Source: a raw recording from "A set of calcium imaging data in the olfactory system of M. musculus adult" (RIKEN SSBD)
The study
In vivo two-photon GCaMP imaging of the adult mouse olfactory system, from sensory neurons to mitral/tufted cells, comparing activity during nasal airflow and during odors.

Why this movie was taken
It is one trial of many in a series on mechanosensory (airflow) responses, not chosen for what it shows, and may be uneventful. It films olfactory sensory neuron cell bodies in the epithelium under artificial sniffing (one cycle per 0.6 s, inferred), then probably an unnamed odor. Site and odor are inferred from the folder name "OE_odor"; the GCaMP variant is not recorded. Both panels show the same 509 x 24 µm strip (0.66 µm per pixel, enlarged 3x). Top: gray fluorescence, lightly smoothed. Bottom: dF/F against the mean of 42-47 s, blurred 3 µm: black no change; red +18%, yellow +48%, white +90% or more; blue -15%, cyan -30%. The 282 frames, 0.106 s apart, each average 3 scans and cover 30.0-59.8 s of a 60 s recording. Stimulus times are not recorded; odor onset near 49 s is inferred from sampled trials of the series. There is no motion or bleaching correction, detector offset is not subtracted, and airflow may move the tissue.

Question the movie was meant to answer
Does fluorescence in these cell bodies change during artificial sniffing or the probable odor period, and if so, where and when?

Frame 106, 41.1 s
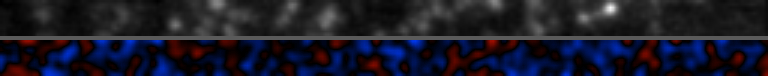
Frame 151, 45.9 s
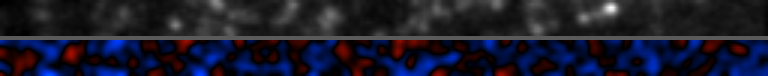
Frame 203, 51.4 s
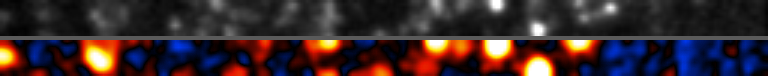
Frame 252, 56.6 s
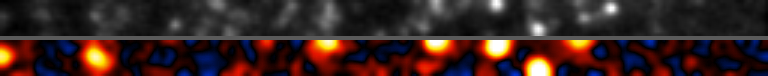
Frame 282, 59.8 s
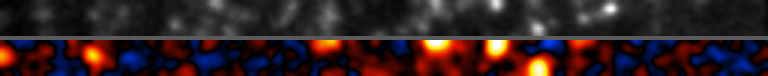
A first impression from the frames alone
Neighboring neurons start at different times, and one rises smoothly within one sniff while another climbs in steps. At 48.7 s the kymograph cell is already strongly raised, while its equally strong partner is still near baseline; by 49.5 s the partner has reached the ceiling too. The kymograph shows the first cell climbing without an obvious pause from about 48.4 to 49.2 s, roughly one sniff, whereas earlier notes measured sniff-spaced jumps in the responder nearest the bright cell. Cells this close probably receive nearly the same odor, so differing receptor affinity, cilia exposure or spike threshold is likelier than odor travel along the strip. The first sniff could cross threshold in a sensitive cell while others need two or three, so a somatic population might encode affinity as the number of sniffs needed. Clipping hides any later steps in the strong cells.

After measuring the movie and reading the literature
Neighboring smell neurons start a fraction of a second apart
In four of four repeats, one smell-sensing cell in a mouse's nose began responding about 0.2 seconds before a neighbor, which then overtook it; the delay was shorter than one sniff, and another cell's apparent stair-steps were mostly a sniff-paced brightness wobble present before the odor.

What cannot be settled comes first: odor and airflow times are unlogged, all four trials are one field with apparently one stimulus, and no concentration or sniff-rate series exists. Cause is therefore inference, and whether two cells start in the same inhalation is unknown.

Seen in 4 of 4 independent trials: the kymograph cell (A) leaves baseline before its partner (B), about 28 µm away. B lags by 0.15-0.25 s at 10% of plateau, and by a similar amount at 15%, in six analysis variants. At 20% the lag survives in only 3 of 4 trials with the default analysis, and by 30% it is gone, so it belongs to the foot of the response. B then overtakes A, reaching half response 0.09-0.31 s earlier in 4 of 4 trials. Of 15 pairs among six cells, four reverse this way in every trial and eleven do not.

The other parts do not hold. A seems to finish within one sniff because the color scale ends at +90%; unclipped, it climbs for over two seconds. The steps of the cell nearest the bright one (C) are mostly a multiplicative wobble: 8-10% at 1.67 Hz before odor, 9-11% during it, and present in a nonresponding area. Removing it cuts C's steps from 10-12% to 1.5-4% of plateau, but edge cells D and F keep residual steps, so a small true component remains possible.

A code in numbers of sniffs is not supported: averaged 10% crossings of six cells span under 0.3 s, against a 0.6 s cycle. Weak cell H might start later but is too noisy to decide.

Could the data handling have made this? Clipping made the 'smooth' rise. Three-scan averaging and smoothing apply equally to all cells and can blur but not order A and B; one scan is about 36 ms. Noise, planted-delay, gamma and ROI tests leave the foot lag intact. The excerpt begins after airflow starts, so no no-sniff control exists.

Best explanation, about 65%: cell-specific kinetics plus sniff-locked optical modulation. Against a stable population order, only 5 of 15 pairs keep one onset order in all trials. One sigmoid (exponent about 2.2) nearly maps A onto B, with residuals above noise, so indicator nonlinearity may explain much of the reversal. Diverse, trial-stable kinetics of these somata are already reported (PMC7335155), as is latency variation (PMC9354957). Only the reversal is left as possibly new. The likely source, Iwata et al. 2017, could not be read.

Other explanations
1. Cells differ by whole sniffs needed (first reader). Against: no whole-cycle lag among six cells; 6 of 6 gain 20-26% of plateau in a 0.6 s window from 48.2 s and 24-35% from 48.3 s. For: weak cell H is not clearly above noise at 48.6-48.9 s (z 2.3, against 12-42 for A-F), with 3 SD onset at 49.1-49.6 s; a late H is possible, though its average crosses 10% at 48.81 s and its noise is three to six times higher. Probability about 0.07.
2. Same calcium course, different indicator operating point. For: Hill map (n about 2.2), rise rms 0.03. Against: rms is about twice the noise (0.013) and the decay residual is -0.06. Probability about 0.25 as the main cause of the A-B difference.
3. Scan timing, movement, averaging or noise makes the A-B lag. Against: one scan takes about 36 ms, sniff-locked displacement of the bright cell is at most 0.22 px, noise and planted-delay tests, 4/4 in all variants at 10-15%. Below 0.03.
4. C's steps are per-sniff calcium increments. For: residuals in D and F. Against: the wobble precedes odor and appears in nonresponding areas. It may include mechanosensory calcium; not separable here. About 0.15.

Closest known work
PMC7335155 (opened, passages read), nearest: OSN somata imaged in freely breathing mice; calcium response kinetics in one field are highly diverse and each cell's waveform is remarkably stable across trials of the same odor when respiration is stabilized. Same: the core finding. Differs: artificial sniffing here; the passages do not mention a reversal between foot and half rise. Its Supplementary Fig. 1, which may show it, was not seen.
PMC9354957 (opened, passages read): waveform and latency vary among 410 OSNs; some show responses to single respirations. Differs: no repeated paired lag in the passages.
PMC12236928 (opened, passages read, a check, preprint): glomerular onset ranks, rank swaps with concentration, larger amplitude with earlier onset; warns that ranks depend on noise and threshold. Differs: glomeruli.
PMC6597857 (opened, passages read): artificial inhalation; OSN terminals give simple transients after each inhalation. Differs: terminals.
PMC7378796 (opened, passages read): OSN input locks to sniffing.
PMC6397951 (not opened; found): glomerulus-specific onset latencies of juxtaglomerular cells.
Left as new: only the foot/half-rise reversal in 4 of 15 pairs of one field.

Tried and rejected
Color panel for kinetics: clips at +90%. Whole-soma traces: A and B partly clip at plateau; never-clipped pixels used. Broken-line fit gave the same B-A sign (0.34, 0.31, 0.30, 0.21 s). G and H left out of pair counts because their crossings are unstable; H is reported in rivals because it could be late. A-before-C holds in 3 of 4 trials only (0.28, 0.23, 0.27, -0.02 s), not claimed. Gain per cycle depends on the chosen start (B 23, 35, 44% from 48.2, 48.3, 48.4 s), so cycle gains are not used as sniff counts. Bright-cell in-plane displacement is small; focal or brightness change is likely, not proved.

